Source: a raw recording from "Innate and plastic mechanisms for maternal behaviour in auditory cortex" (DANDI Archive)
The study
The authors imaged calcium in excitatory or inhibitory neurons of the auditory cortex of female mice during pure tones, recorded pup distress calls, and calls morphed to be faster or slower. They ask how much cortical sensitivity to pup calls is innate, and how experience with pups and oxytocin shape it.

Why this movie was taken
It is one of many recordings comparing females with different pup experience. This virgin (C57BL/6) was co-housed with a mother and litter, tested for retrieval every 12 hours, and imaged when she had just begun to retrieve pups. Two-photon imaging in vivo of a calcium indicator (not named) in excitatory neurons; a cell brightens as calcium rises with firing. Calls with changed intervals between syllables were played; the session name includes 71b, a call listed as prototypical, and numbers that may be the morphs (unsure). Sound times are not stored, so no change can be tied to a sound. One grey panel, about 0.26 s per frame, 59.14 s taken from within a longer recording (raw frames 290-523 of 2020). Three-frame running mean (0.8 s), slight smoothing, fixed contrast, no motion or bleaching correction. Scale not recorded; the picture may be rotated or mirrored. The excerpt was not chosen for its content and may be uneventful.

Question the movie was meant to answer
Do excitatory neurons change brightness while tempo-morphed pup calls are played, and if so which cells and how often?

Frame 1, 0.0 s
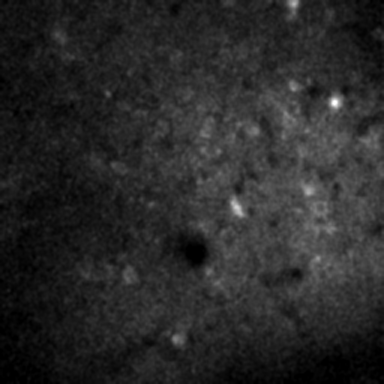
Excitatory neurons of the auditory cortex, probably in the upper layers, are seen here through a calcium indicator in a virgin female that has just begun retrieving pups. These cells receive sound-driven input from the thalamus and from cortical neighbours. When they spike, calcium enters through voltage-gated channels, and the indicator brightens and then fades more slowly than the spikes themselves. In other work, local inhibition keeps such firing sparse and oxytocin can shift its balance with excitation, a possible route by which experience with pups broadens responses to call tempo. The recording probes which cells respond when the intervals between syllables are changed.

At this moment most cell bodies barely stand out from the neuropil, the mesh of labelled dendrites and axons, which suggests low resting calcium. One cell has a dim ring around a darker centre, as expected when indicator fills the cytoplasm but not the nucleus. The large round void is probably a blood vessel cut across, and the smaller gaps are vessels or unlabelled cells. A very bright compact spot and an elongated body stand out, with a few fainter somata. A single frame cannot separate recent firing from high indicator expression or a filled, unhealthy cell; only a rise and decay would indicate activity.

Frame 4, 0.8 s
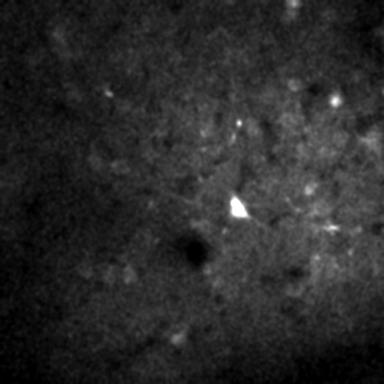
One excitatory neuron most likely fires a burst here, and its calcium spreads into processes as well as its soma. The elongated body more than doubles in brightness above its surroundings within about a second, becoming a saturated, triangular soma with a thin process leaving its lower corner, the form of a pyramidal neuron. A short horizontal neurite and several small puncta brighten over the same 0.8 s, and the neuropil between the cells also begins to rise, so many dendrites and axons of other neurons are probably active too.

A shift in depth is the main alternative, because it too can bring a soma and neurites into view. The vessels and unlabelled gaps argue against it: they carry no indicator and stay the same while the cell brightens. The nearby ring-shaped cell becomes harder to make out as neurites beside it brighten, and the compact bright spot dims a little. Most other somata show no clear rise. A fade of the triangular cell in the same place would strengthen the case for firing, since heavy indicator filling alone would not fade.

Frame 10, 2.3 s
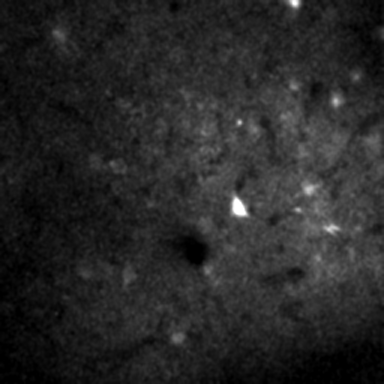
The triangular neuron and the neurites that lit with it start to lose calcium, as expected after a short burst. Its soma peaks near 1.0 s and is still saturated at 2.3 s, but the saturated area has already shrunk by roughly a quarter, so clearance has probably begun behind the clipped signal. This weakens the idea of a cell that is simply overfilled with indicator. Its thin lower process disappears, and the horizontal neurite rises to a peak at about 1.5 s and then dims, the fast rise and slower fall of a calcium transient.

Other neurons join at slightly different times. The neuron beyond the triangular cell gains short, stubby processes as a thin neurite above it appears near 1.5 s and then fades, which fits a small burst reaching its proximal dendrites. A soma at the field edge also brightens, and a dim soma comes into view beside the compact bright spot. The neuropil peaks about 6–8% up at 1.3 s and falls back, so many unresolved processes probably shared this moment of activity.

The dark vessel-like gaps look sharper but keep their positions, so a small focus change may contribute without explaining the sequence.

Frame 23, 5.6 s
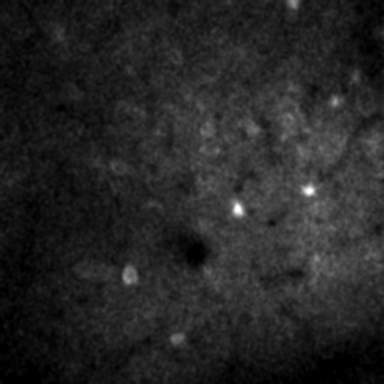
Two more excitatory neurons brighten at separate times, most likely from spike bursts. The soma beyond the triangular cell rises sharply between 3.3 and 4.1 s, peaks near 4.6 s and partly fades by 5.6 s. Its fast rise and slower fall fit calcium entry followed by clearance and the indicator's slower unbinding, and the vessels and dark gaps stay put throughout the rise. Neuropil brightness also peaks briefly near 4.1–4.4 s, so this burst is not isolated.

A second soma, on the other side of the large vessel, stays dim until 5.1 s and is bright by 5.6 s, with a paler centre as in a cytoplasm-filled cell. The tissue begins to shift just then, so movement could contribute, and its decay is not yet visible.

The triangular cell continues the decline that began after 1.0 s: its saturated core shrinks throughout and the horizontal neurite fades smoothly in place. A gradual loss of calcium explains this better than a drifting plane, because the gaps around them do not change with it. Most other somata stay quiet, suggesting sparse firing, of unknown relation to sound.

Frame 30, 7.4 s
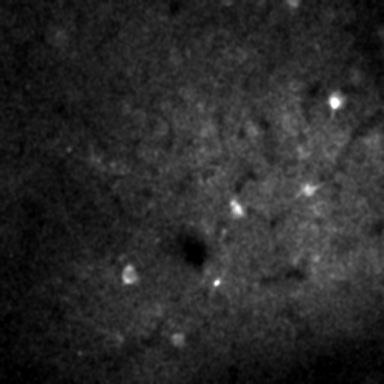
Firing passes to other neurons while earlier ones recover. A soma beside a dark gap, farther along the brighter neuropil, brightens steeply between 6.9 and 7.4 s with a thin process emerging below it, as expected if spikes raise calcium in soma and proximal dendrite together. A punctum beside the large vessel lights up at the same time, and the neuropil brightens by about 8–14% near 7.4 s. This looks like another brief moment of shared activity rather than one cell acting alone.

The neuron beyond the triangular cell fades until about 6.1 s, completing its decay, and by 7.2–7.4 s thin processes extend from both sides of it with a small rise in its soma, so its dendrites were probably active again. The triangular cell dims further.

The pale-centred soma across the large vessel stays near its peak from about 6.1 to 6.7 s and has begun to decline by 7.4 s, which fits a burst better than steady labelling.

The brain does move here: between about 5.4 and 6.5 s the whole picture shifts by a small fraction of a soma width, and the fine background pattern changes. That may have helped the pale-centred cell appear, but it came before the steep rise near 7 s.

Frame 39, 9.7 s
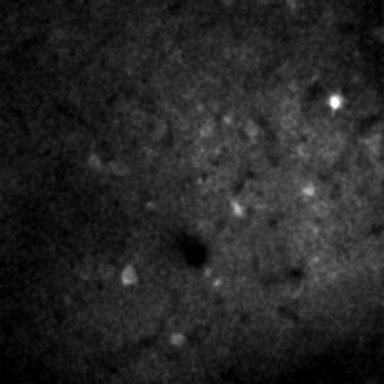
Several neurons clear calcium together, each from its own earlier burst. The soma beside the dark gap grows brighter until about 8.0 s, then its saturated core shrinks to about half by 9.7 s while its position holds. A burst or short train followed by clearance fits this better than a constantly bright cell in steady focus. The pale-centred soma loses nearly half of its brightness above the neuropil over the same interval, and the triangular cell keeps fading.

The neuron beyond the triangular cell keeps its side processes until about 8.2 s, then loses them and returns to a compact soma, as dendrites clear their calcium. A neighbour just below it shows a clearer ring of cytoplasmic indicator by 8.7–9.0 s; this is probably a quiet, nucleus-excluding cell standing out as the light around it falls, though a small depth change could add to it. A soma in the dimmer neuropil also brightens to a peak near 8.2 s and then fades, a small additional event.

Most other neurons show no distinct rise, so the activity remains confined to few cells.

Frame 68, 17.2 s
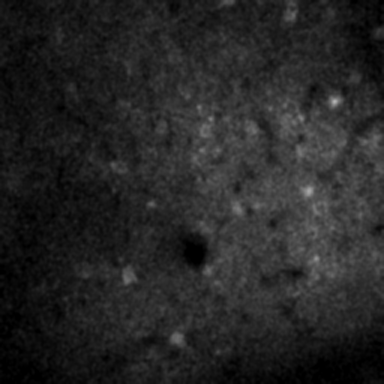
The neurons that fired earlier clear their calcium during a mostly quiet interval. The neuron beside the dark gap rises slightly once more near 10.3 s, leaves saturation by 12.3 s and keeps fading, with a time constant of about 3 s. The pale-centred soma falls along a similar curve and the triangular cell more slowly, each approaching a steady level. Smooth declines of this kind, with fixed vessels and an unusually stable background pattern, are best explained by calcium clearance. This confirms that these cells were active and not just heavily filled. The neuron beyond the triangular cell dims slightly.

Small events still occur. The punctum beside the large vessel lights again at about 11.5 s. Other puncta and a short neurite segment flash between 11.0 and 13.6 s, each rising within about a second and gone by 15.9 s, so they are probably brief calcium rises in dendrites or axons. A soma at the field edge beyond the dark-gap neuron brightens between 13.4 and 14.3 s and then decays over about 3 s, a good candidate for an isolated burst. No broad rise among somata appears.

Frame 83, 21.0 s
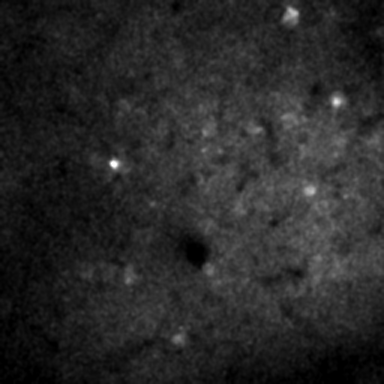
The brain moves between about 17.9 and 19.3 s, then several neurons and one small process become active. The picture shifts by a small fraction of a soma width, the fine background pattern changes and stays changed, and a soma touching the large vessel comes into view. This is one of the clearest true plane shifts so far, so the brightening of the compact soma in the brighter neuropil by 18.9 s cannot be assigned to firing alone. The neuron beside the dark gap dims until about 19.2 s and recovers by 20.2 s to a new steady level, which may also partly reflect the new plane.

A clearer calcium event follows. At the site of a faint, ring-like soma in the dimmer neuropil, a compact spot appears by 20.5 s and saturates by 21.0 s, after the movement has ended and with the vessels unchanged. It is smaller than neighbouring somata, so it may be a dendrite or a soma clipped at its edge. Its decay is not yet visible.

The angular soma at the field edge brightens in two steps, near 19.1 and 20.6 s, as it did earlier, so only its second rise is clear of the movement. Two somata on the dimmer side of the large vessel stay dim, arguing against a general gain in signal.

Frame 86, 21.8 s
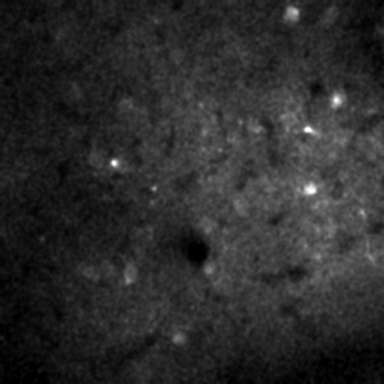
Many processes light up together as the compact soma fires, the first clear sign here of activity shared across the local network. The compact soma climbs over successive frames and saturates by 21.8 s in the same place. Between it and the soma beside the dark gap, a short tapered process goes from invisible to saturated between 21.2 and 21.8 s, and thin neurite segments appear toward the field edge. The neuropil rises at the same time on both sides of the large vessel. Neuropil signal in other cortex pools the calcium of axons and dendrites from many neurons (PMC5519560), so a burst of shared input or output would produce this.

Focus drift is a weaker explanation. The background pattern and the unlabelled vessels stay stable over this step, unlike during the movement around 18–19 s.

The small spot in the dimmer neuropil peaks at about 21.2 s and begins to fall while a faint soma beside it becomes clearer. The spot therefore looks like a separate process with its own brief calcium rise. Most somata do not brighten strongly, so the shared event is mainly in neuropil and a few cells.

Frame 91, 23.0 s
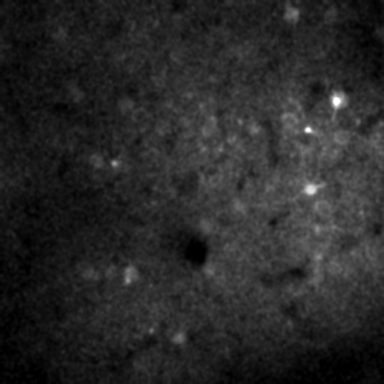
The shared rise subsides while individual neurons start new events. Neuropil brightness peaks near 22.0 s, about 14% up on the brighter side and 23% on the dimmer side, and has fallen back by 23.0 s; the neurites toward the field edge vanish with it. The compact soma dims slightly from its peak but keeps a side process, and the tapered process shrinks to a spot. Calcium clearance accounts for these fades, as the vessels and gaps keep their places.

The pale-centred soma across the large vessel brightens between about 21.8 and 22.3 s and then falls, so it took part in the same moment as the compact soma. A faint soma in the dimmer neuropil brightens a little at the same time. The soma beside the dark gap holds steady until 22.5 s, then brightens to saturation by 23.0 s as a thin process appears below it; soma and proximal dendrite rising together fit a burst.

The small spot in the dimmer neuropil fades along a smooth curve with a time constant of about 1.4 s, which supports a local calcium transient. Nucleus-excluding rings stand out better in nearby quiet cells as the surrounding light falls, and a small focus change cannot be excluded.

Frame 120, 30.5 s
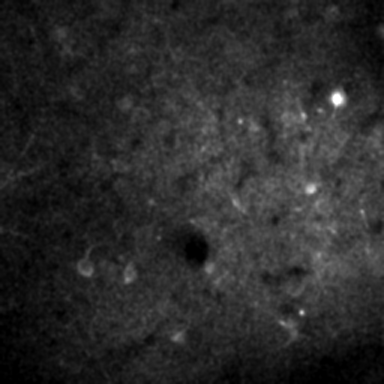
The compact soma and the neuron beside the dark gap fire in turn, with dendrites lighting alongside their somata. The compact soma brightens again from 23.4 s and shows two opposed processes that rise with it, peak near 24.1 s and are nearly gone by 25.6 s. A neurite below it, a segment toward the field edge and the tapered process light within the next second. Because each rises quickly and fades in the same place, they are probably calcium transients in dendrites, some perhaps from cells outside this plane.

The neuron beside the dark gap dims to a low near 26.9 s, then rises to saturation by 28.7 s, and its lower process brightens and fades sooner than the soma. The ring-shaped soma, vessels and compact soma change little, so a burst fits well. A punctum with a tail flashes near 27.9 s.

By 30.5 s another coordinated moment arrives. A ring-shaped soma beyond the large vessel brightens with a curved process, neurites light in distant neuropil, and neuropil brightness rises by about 7% on the brighter side and 16% on the dimmer side. A soma and its own process appearing together, between neighbours that do not change, suggest firing more than a new depth, although the background pattern also changes slightly near 30 s.

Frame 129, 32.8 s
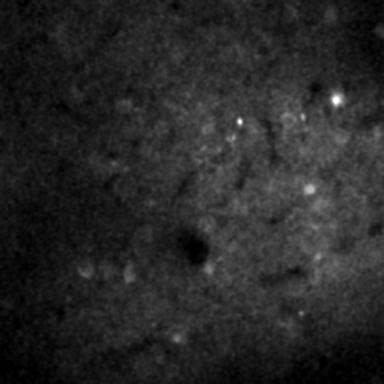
The cells and neurites that lit at 30.5 s now clear their calcium. The curved process on the ring-shaped soma beyond the large vessel, and the neurites in distant neuropil, are largely gone by 31.2–31.7 s, while the soma itself fades more slowly and levels off above its earlier brightness. The background pattern and vessels are at their steadiest of the recording so far, so loss of focus is an unlikely cause.

The neuron beside the dark gap stays saturated, but its bright core shrinks steadily to about a quarter of its area, and its lower process is nearly gone by about 31 s. In layer 5 pyramidal neurons, calcium signals rise and fall more slowly in the soma than in the dendrites (PMC6974354), which would explain why processes vanish first.

A small punctum, dim until 31.7 s, brightens to saturation by about 32.5 s, as fainter puncta appear beside it. It flashed in the same place near 27.9 s, so it is probably one dendrite or axon active again. The compact soma stays nearly steady and other somata show no clear rise.

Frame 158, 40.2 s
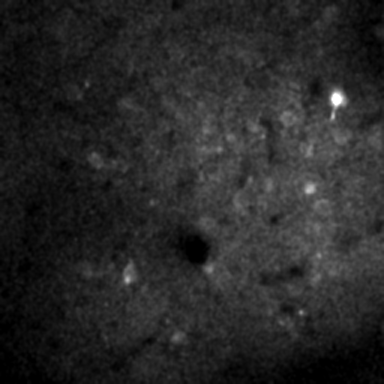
Several neurons repeat earlier events, which shows that the same cells fire more than once. The compact soma brightens from about 34.9 s and the same two opposed processes appear beside it, peak near 35.6 s and fade within a second, as at 24 s. The ring-shaped soma beyond the large vessel rises twice more, near 33.5 and 37.5 s, and decays each time. The neuron beside the dark gap fades until about 36 s, then rises in two steps, at 36.7 and 38.5 s, to saturation with its lower process lit.

A recurring profile could also mean that the tissue revisits one depth. However, the vessels and quiet ring-shaped cells look the same before, during and after each event, and the cells do not peak together. Recurrent spiking, with the same proximal dendrites filling with calcium each time, explains this better.

The small saturated punctum is nearly gone by 35.3 s. Near 40 s the background pattern shifts slightly as nucleus-excluding rings sharpen, a dim soma appears in the dimmer neuropil and a tapered soma beyond the large vessel brightens at its base. These last changes could be the start of firing or a small change of plane.

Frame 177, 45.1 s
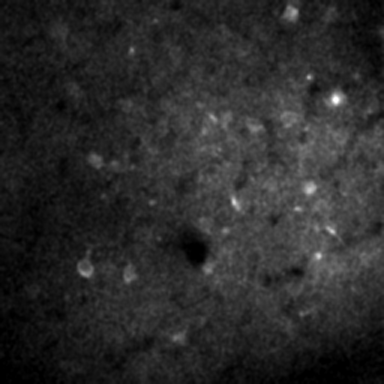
Two excitatory neurons give clean calcium transients here. In the dimmer neuropil, a soma that was faint at 40.2 s brightens sharply by 41.0 s, dips, rises again to a peak near 42.3 s, then decays smoothly with a time constant of about 2 s, losing most of its rise by 45.1 s. Two spike bursts about 1.5 s apart, followed by clearance, explain this. The angular soma at the field edge brightens between 41.3 and 42.2 s and then also decays, more slowly, to about half its peak by 45.1 s. It has now brightened at least three times in the same place. The tapered soma beyond the large vessel rises briefly with the first of these events.

The neuron beside the dark gap loses its lower process by 42.2 s while its bright core shrinks, as after its earlier burst.

From 43.3 s branching neurites light in the upper part of the brighter neuropil, peak near 44 s and fade, probably the dendritic arbor of an active cell. By 45.1 s the ring-shaped soma beyond the large vessel and its curved process light up again, while its neighbours are steady. No broad rise among somata accompanies these events, although neuropil begins to brighten at the end.

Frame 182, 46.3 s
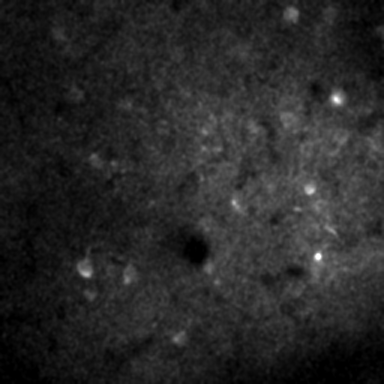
At least two neurons fire almost together and fill their dendrites with calcium. The ring-shaped soma beyond the large vessel brightens to about 45.6 s as its process lengthens into an arc, and a small bright soma or dendritic trunk in the brighter neuropil saturates with several fine branches radiating from it. Both sets of processes lose about half of their rise within about 0.7 s of the peak, while both somata fade more slowly. In other pyramidal neurons calcium signals are also slower in the soma than in dendrites (PMC6974354), so the vanishing arc does not need a change of depth. The large vessel and the pale-centred neighbour of the ring-shaped cell stay the same throughout.

The process at the site of the old triangular cell, a thin neurite above the compact soma and neurite segments nearby light in the same second, and the neuropil rises by about 10%. This is another coordinated moment in which many processes and a few somata are active. The compact soma itself holds nearly steady.

By 46.3 s a faint soma appears just below the ring-shaped cell, perhaps starting its own event.

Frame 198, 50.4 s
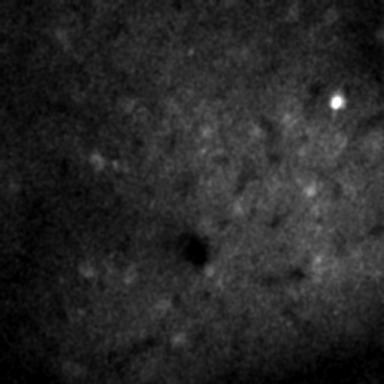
A cell below the large vessel fires and its dendritic arbor lights with it. It is barely visible at 47.1 s, is star-shaped with several long radiating processes at 47.6 s, loses most of these by 48.4 s and is faint by 49.2 s. The processes peak slightly before the soma and lose half of their rise in about 0.6 s, against about 1.5 s for the soma. Spikes spreading back into a pyramidal cell's dendrites would do this, with thin branches clearing calcium first. The large vessel and the somata on either side stay the same through the rise, so a passing change of depth is unlikely.

The neuron beside the dark gap rises again, near 46.7 s and near 49.0 s. Its lower process brightens with each rise and is mostly lost by 50.4 s while the soma stays bright, as in its earlier bursts. The small bright soma and the ring-shaped cell dim gradually after their shared event, which fits clearance.

The tissue starts to move at about 49.7 s: the picture shifts slightly and the background pattern changes by 50.4 s. A pair of faint somata in the dimmer neuropil that strengthens at that time may therefore owe its appearance to the new plane.

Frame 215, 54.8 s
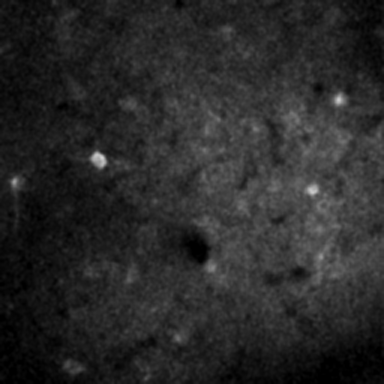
The brain moves more in this interval than at any earlier time, so new brightening must be read cautiously. The picture shifts by a small fraction of a soma width and the background pattern changes repeatedly from about 50 s. By 51.2 s a cluster of small puncta lights up in the neuropil beyond the large vessel, largely fading by 52.0 s and gone by 52.7 s. Spikes invading one neuron's axonal swellings or dendrites could make scattered points rise and fall together. A field-edge soma with a thin descending process and another soma near the tissue edge appear at the same time, probably in part because the plane has changed.

A soma in the dimmer neuropil clearly brightens by 51.2 s, partly fades, then jumps to near saturation between 54.0 and 54.8 s. It was already active in the same place at 41–42 s, so a second period of bursting is plausible, though the plane also shifts as it jumps and no decay is visible yet. The field-edge soma and its process strengthen at the same time.

The neuron beside the dark gap leaves saturation by about 53 s in a smooth fall like those after its earlier bursts, which suggests calcium clearance. Brightening remains limited to a few cells.

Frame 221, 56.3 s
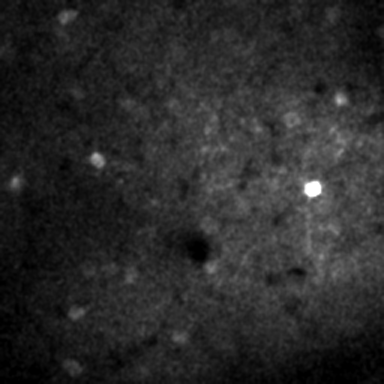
A neuron in the brighter neuropil, the nearer to the large vessel of the two bright somata there, probably fires a strong burst or train of spikes. Its soma is steady to 55.0 s, climbs at 55.3 s, saturates by 55.6 s and is still spreading at 56.3 s, partly because clipping makes a brighter cell look larger. A long, straight process below it is clear by 55.8 s, just after the soma, as expected if spikes also raise calcium in a dendrite. No decay is visible yet.

Depth has changed too, so refocusing may have exposed that process. A nearby nucleus-excluding ring sharpens, somata emerge at the tissue edge and in the dimmer neuropil, and the field-edge soma's descending process fades.

The soma that jumped by 54.8 s now dims gradually while holding its position. That partial decay supports a spike burst followed by calcium clearance, though drift could contribute. Opposite changes in these two cells argue against a uniform change in signal.

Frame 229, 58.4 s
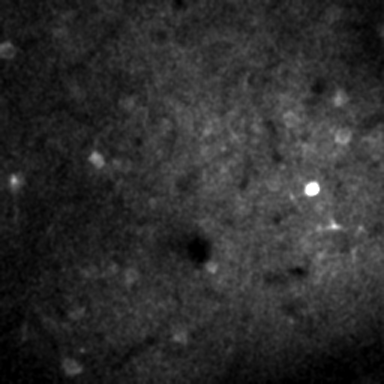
The strongly bright neuron beyond the large vessel begins to clear calcium after a large burst or train. Its saturated core stays at full size until about 57.3 s and then shrinks by roughly a third by 58.4 s in the same place, so its true brightness is falling behind the clipped signal. Its long lower process fades from 56.6 s, before the soma does. In layer 5 pyramidal neurons dendritic calcium signals are likewise faster than somatic ones (PMC6974354), so clearance explains this well, though some loss of focus may add to it.

Other activity is small and scattered. A short branched neurite below the saturated cell brightens by 58.1–58.4 s, probably a dendrite with a calcium rise, and single puncta flash and fade. The neuropil rises by about 8–10% near 58.4 s, strongest toward the edge of the brighter neuropil rather than evenly, another moment of shared activity or a small change in depth. One quiet neuron's nucleus-excluding ring sharpens as another blurs, so the plane is not perfectly still.

The neuron that jumped at 54.8 s falls to about half of its peak by 57.3 s and then rises slightly near 58.1 s, a possible weak second burst.

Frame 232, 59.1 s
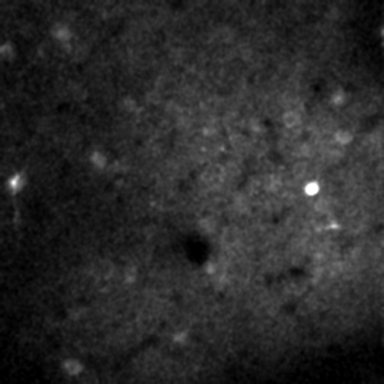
The field-edge neuron with the descending process probably fires as the excerpt ends. Its soma brightens frame by frame from 58.4 s until its core is near saturation at 58.9–59.1 s, and its process becomes clearer from 58.6 s, as expected if spikes load soma and dendrite together. It brightened earlier in the same place, so this is at least its second event. Its more angular outline leaves room for some refocusing, and no decay is seen before the end.

The neuron that jumped at 54.8 s dims further in place after its small second rise. The strongly bright neuron is still saturated, but its core is now only about half as large as at its peak, so its recovery is under way. The branched neurite shrinks to a short segment as its calcium falls.

Over the whole excerpt, a small set of neurons fires repeatedly at staggered times, with a few moments when neurites and neuropil rise together. Without sound times, these events cannot be called responses to call tempo.

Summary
Excitatory neurons of the auditory cortex integrate thalamic and local input. Their spikes admit calcium, which brightens the indicator within about a second and then clears over seconds, while local inhibition, in other work, keeps firing sparse. Here most somata stayed close to neuropil brightness, and about ten cells or parts of cells gave clear transients in fixed places, with decay time constants of roughly 1.5–5 s.

Dendrites often lit with their somata and faded first, as in the curved process of the ring-shaped cell (30.5 and 45.6 s) and the star-shaped arbor (47.6 s). Vessels and quiet ring-shaped cells kept their form through these events, so changing depth does not explain them. The brain did shift slightly near 5.5 s, near 18–19 s and between about 50 and 55 s, and brightening at those times is less certain.

Firing was mostly staggered. At a few moments, above all near 22 s and also near 1.3, 7.5, 30.5 and 45 s, neurites, a few somata and the neuropil rose together by about 6–23%. Most somata did not join.

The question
The movie answers this for brightness but not for call tempo. Excitatory neurons do change brightness, and several do so repeatedly in 59 s. The neuron beside the dark gap rises at least seven times (including 7, 23, 28, 37–39, 47 and 49 s). The compact soma has five clear events (4, 22, 24, 35 and 55 s). The ring-shaped soma has four (30, 33.5, 37 and 45 s), and the angular field-edge soma, the pale-centred or tapered soma across the large vessel and the dim-neuropil soma have about three or four each. The star-shaped cell and the small bright soma at 45.6 s each give one strong event. The early triangular cell fires strongly once, near the start. Events during the brain shifts are less secure. Sound times are needed before any of these can be called a response or a tempo preference, and saturation hides the true size of the largest events.

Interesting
1. Neuropil brightens in brief, shared surges, the largest at 22 s (about 14% on the brighter side and 23% on the dimmer side), together with several neurites and a few somata. Their uneven spread argues against a uniform change in illumination. Call-locked input, spontaneous network activity or arousal could cause them, with some contribution from movement. I am fairly confident of the surges and unsure of their cause. Recording sound times, pupil and locomotion, with a calcium-independent label, would separate these.

2. The compact soma has moderate events at 4, 22, 24 and 35 s, but at 55 s it becomes much brighter and stays saturated to the end, its saturated core shrinking only after about 57.3 s. A long spike train is plausible (moderate confidence), though a brain shift had just ended and clipping hides the peak. Unclipped imaging with cell-attached recording would show how long it fires.

3. Dendrites fade faster than their somata in at least three cells: processes lose half of their rise in about 0.6–0.7 s, the somata in about 1.2–1.7 s. Layer 5 neurons show the same contrast in other work (PMC6974354), and thin branches with more membrane per volume should clear calcium faster. My confidence is moderate, because frame averaging and small movements blur the timing. Faster volumetric imaging with a structural marker would test it.

